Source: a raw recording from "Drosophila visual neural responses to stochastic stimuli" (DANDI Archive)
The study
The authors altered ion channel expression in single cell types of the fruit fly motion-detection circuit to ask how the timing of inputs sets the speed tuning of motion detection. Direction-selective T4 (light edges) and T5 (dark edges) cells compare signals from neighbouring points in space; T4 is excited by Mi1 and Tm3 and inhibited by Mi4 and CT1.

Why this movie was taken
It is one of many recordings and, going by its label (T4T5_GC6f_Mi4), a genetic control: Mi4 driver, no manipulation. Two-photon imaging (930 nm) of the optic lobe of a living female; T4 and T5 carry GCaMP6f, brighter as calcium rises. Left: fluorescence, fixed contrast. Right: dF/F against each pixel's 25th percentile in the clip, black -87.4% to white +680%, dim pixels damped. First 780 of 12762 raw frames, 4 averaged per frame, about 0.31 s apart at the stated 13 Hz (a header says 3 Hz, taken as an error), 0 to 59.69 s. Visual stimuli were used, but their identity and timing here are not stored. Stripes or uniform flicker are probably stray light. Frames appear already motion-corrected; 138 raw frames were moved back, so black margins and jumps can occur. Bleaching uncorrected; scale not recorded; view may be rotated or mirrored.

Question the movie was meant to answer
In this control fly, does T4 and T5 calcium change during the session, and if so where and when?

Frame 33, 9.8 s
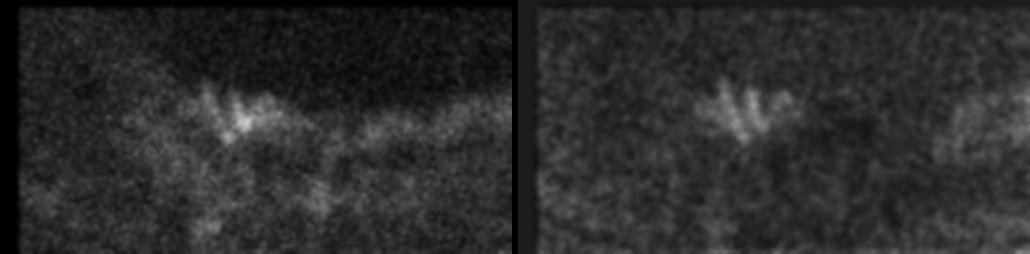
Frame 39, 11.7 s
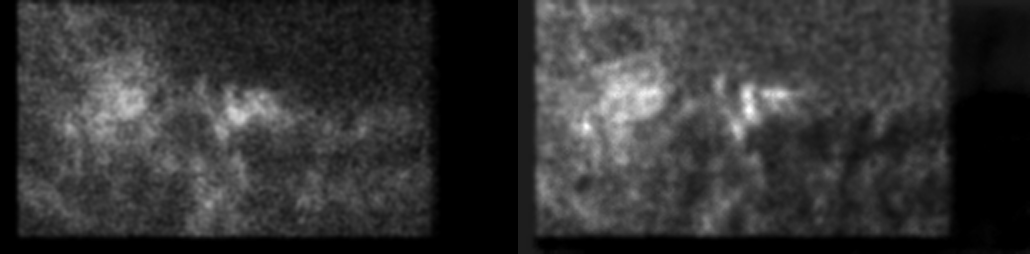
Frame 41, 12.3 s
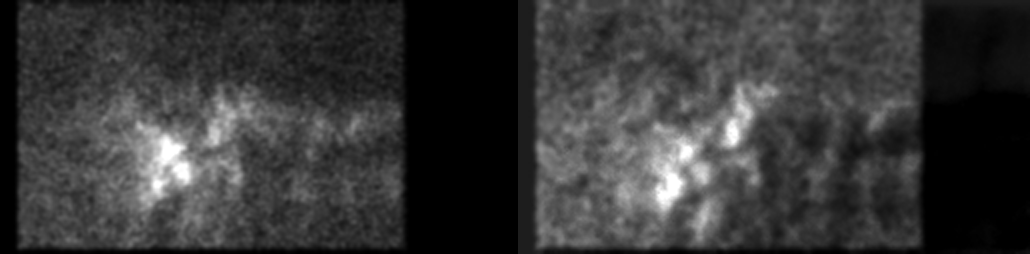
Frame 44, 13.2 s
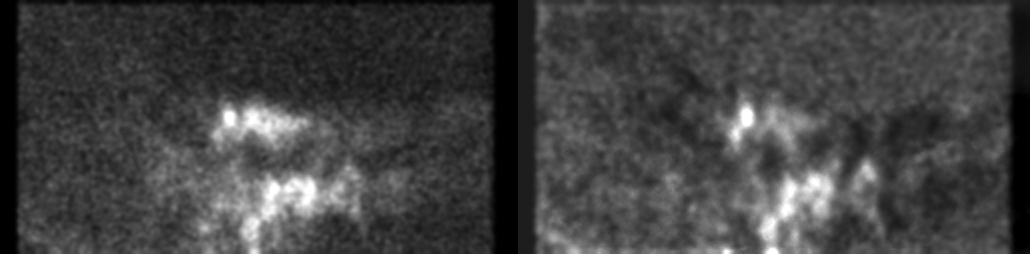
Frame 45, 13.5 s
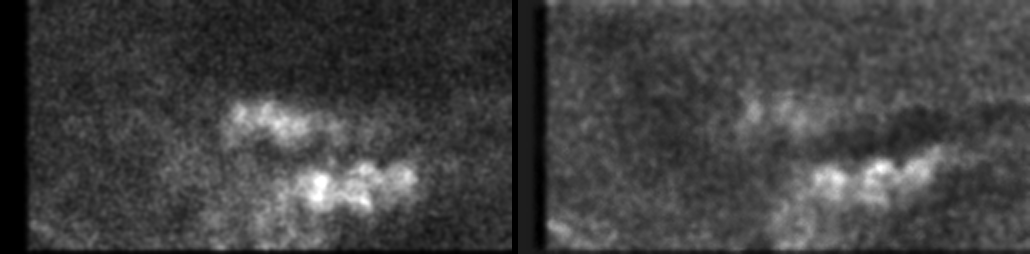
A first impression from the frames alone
Outward sequences fall late in each light change and inward ones early, so the imaged columns may view one side of the screen. Seen: background light climbs from about 8.9 s, but the outward relay runs only at 11.4-14.2 s. It falls from about 20 s, but the second outward relay runs at 23.7-26.5 s, when the field is almost dark. Inward relays are early instead. The upper band peaks at 33.5-34.2 s while the background is still low, with a plateau only by about 38 s. The fourth runs at 44.9-47.4 s with the background still high at 47.7 s, and dark by 51.1 s. Inference: an edge that gradually fills or empties the screen would reach these columns last when moving one way and first when moving the other. This timing is independent of the direction of travel in the tissue and supports edge wipes over whole-field flashes. It may also allow visual field position to be estimated without a stimulus log.

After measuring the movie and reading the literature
Moving-edge timing read from stray stimulus light
In one control fly, motion-sensing cells respond late in two changes of stray screen light and early in the next two, in reversed order, as expected if edges swept the screen one way and then back while the imaged cells viewed mostly one half of it; the same timing was clear in two of the four other flies that could be tested.

T4 and T5 cells form a map of the visual world, so an edge crossing the screen should activate them in sequence, and in reverse when it returns. The first reader proposed that leaked screen light gives the clock, and that outward sequences are late and inward ones early because the columns view one side.

What is missing comes first. No stimulus log is stored, so no test can prove that the stimulus was an edge or where the cells look. The light-only test failed to repeat: in four other control movies the expected mirroring won 10 or 11 of 24 comparisons, chance level. The source paper could not be opened.

In this movie the observation largely holds. Two rises and two falls of background light begin near 9, 21, 33.5 and 46 s. In the first two, activity runs from the oblique arm to the right of the lower band; in the last two, from the right of the upper band to the arm. After the sweep midpoint fall 95% of 378, 100% of 195, 2% of 219 and 22% of 118 blocks, and this survives different delays and midpoints. Light leakage here also has two unequal steps whose order is kept within a pair and reversed between pairs, in 6 of 6 comparisons, although only 5 of 12 separate patches show all six.

The reversal of order is seen in 4 of 4 other testable movies. Lateness is less general: clear in all four changes in 2 of 4, and in 1 of 4 with each movie's own midpoints. It would belong to the place imaged, not be a rule.

Several measurements disagree. A stationary patch is bright from 9.5 s, early in the first ramp, and the arm fires again near 49 s. Mirror slopes vary from -0.55 to -2.71, and some sums do not fit a short positive delay.

Processing could mislead in three ways. Four-frame averaging limits timing to about 0.3 s, below the 1-3 s orders discussed. Shifted frames spoil part of the first change and some of the second, but not the third and fourth. The 60 s excerpt holds each condition once, so repeats within the fly are untested. The percentile-based dF/F panel was not used for timing.

The best reading is ordinary: reversing edges over retinotopic motion detectors, whose topography and layer tuning are established (nearest opened paper PMC5582866). What may be new is only the use of stray light as a clock, shown well in one movie. The full recording or a stimulus log would decide it.

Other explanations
Whole-field ramps with sites differing in threshold: predict the same order in both rises. The order reverses in 5 of 5 movies (main included; rho -0.51 to -0.84) and light and dark share it within a pair. About 5%.
Other moving or expanding patterns that fill the screen, not single edges: not excluded by these data. About 8%.
Intrinsic travelling wave: predicts no common clock between flies; ramps and responses share one within about 1-2 s. About 1%.
Sample movement or registration: contributes in R1 and R2, where frames were shifted, but no R3 or R4 frame lost over 10% of its area and the reversed order is there. About 3% for the whole pattern.
Background as scattered GCaMP light: plateaus last 5-8 s while most tissue transients last 1-2 s, so not the main cause, but it contaminates the other movies' traces.
Columns centred on the screen, phase set by which subtypes respond: fits rec_15983098 and is not excluded for rec_15982208; in main the R2-R4 medians lie 1.7 s from the midpoint. About 15% for main.

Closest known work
Nearest: PMC5582866 (opened, passages). T4/T5 subtypes have layer-wise direction selectivity, also measured with ON and OFF edges, in a retinotopic optic lobe. Same biology; it uses known stimuli and does not read sweep phase from stray light.
PMC5047565 (opened, passages): T4/T5 terminals map motion direction topographically; gratings, no within-sweep timing.
PMC2876097 (opened, passages): blowfly tangential-cell dendrites show a retinotopic map of local direction preference; other cells, no stray-light clock.
PMC13211874 (opened, passages): T4/T5 calcium imaging with moving bars and edges; position not inferred from leaked light.
PMC7069908 (not opened, seen): review of fly motion vision.
Left as new: only the use of leaked light as a stimulus clock in this dataset. One shallow search found no precedent, which is weak evidence of novelty.

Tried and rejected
A simple background box in main gave false dips from black margins; replaced by a masked one. A median of 8-bit values was too coarse and its crossing table failed with NaN. Darkest-decile and low-percentile background estimates in the other movies did not give a repeatable mirror test. rec_15982536 dropped: meaningless ramp normalisation. Own-midpoint values for R2 and R4 in rec_15982208 are undefined (trace never reached 90%), so the printed zeros there were not counted. Edge speed in degrees was not estimated: screen geometry is not stored.

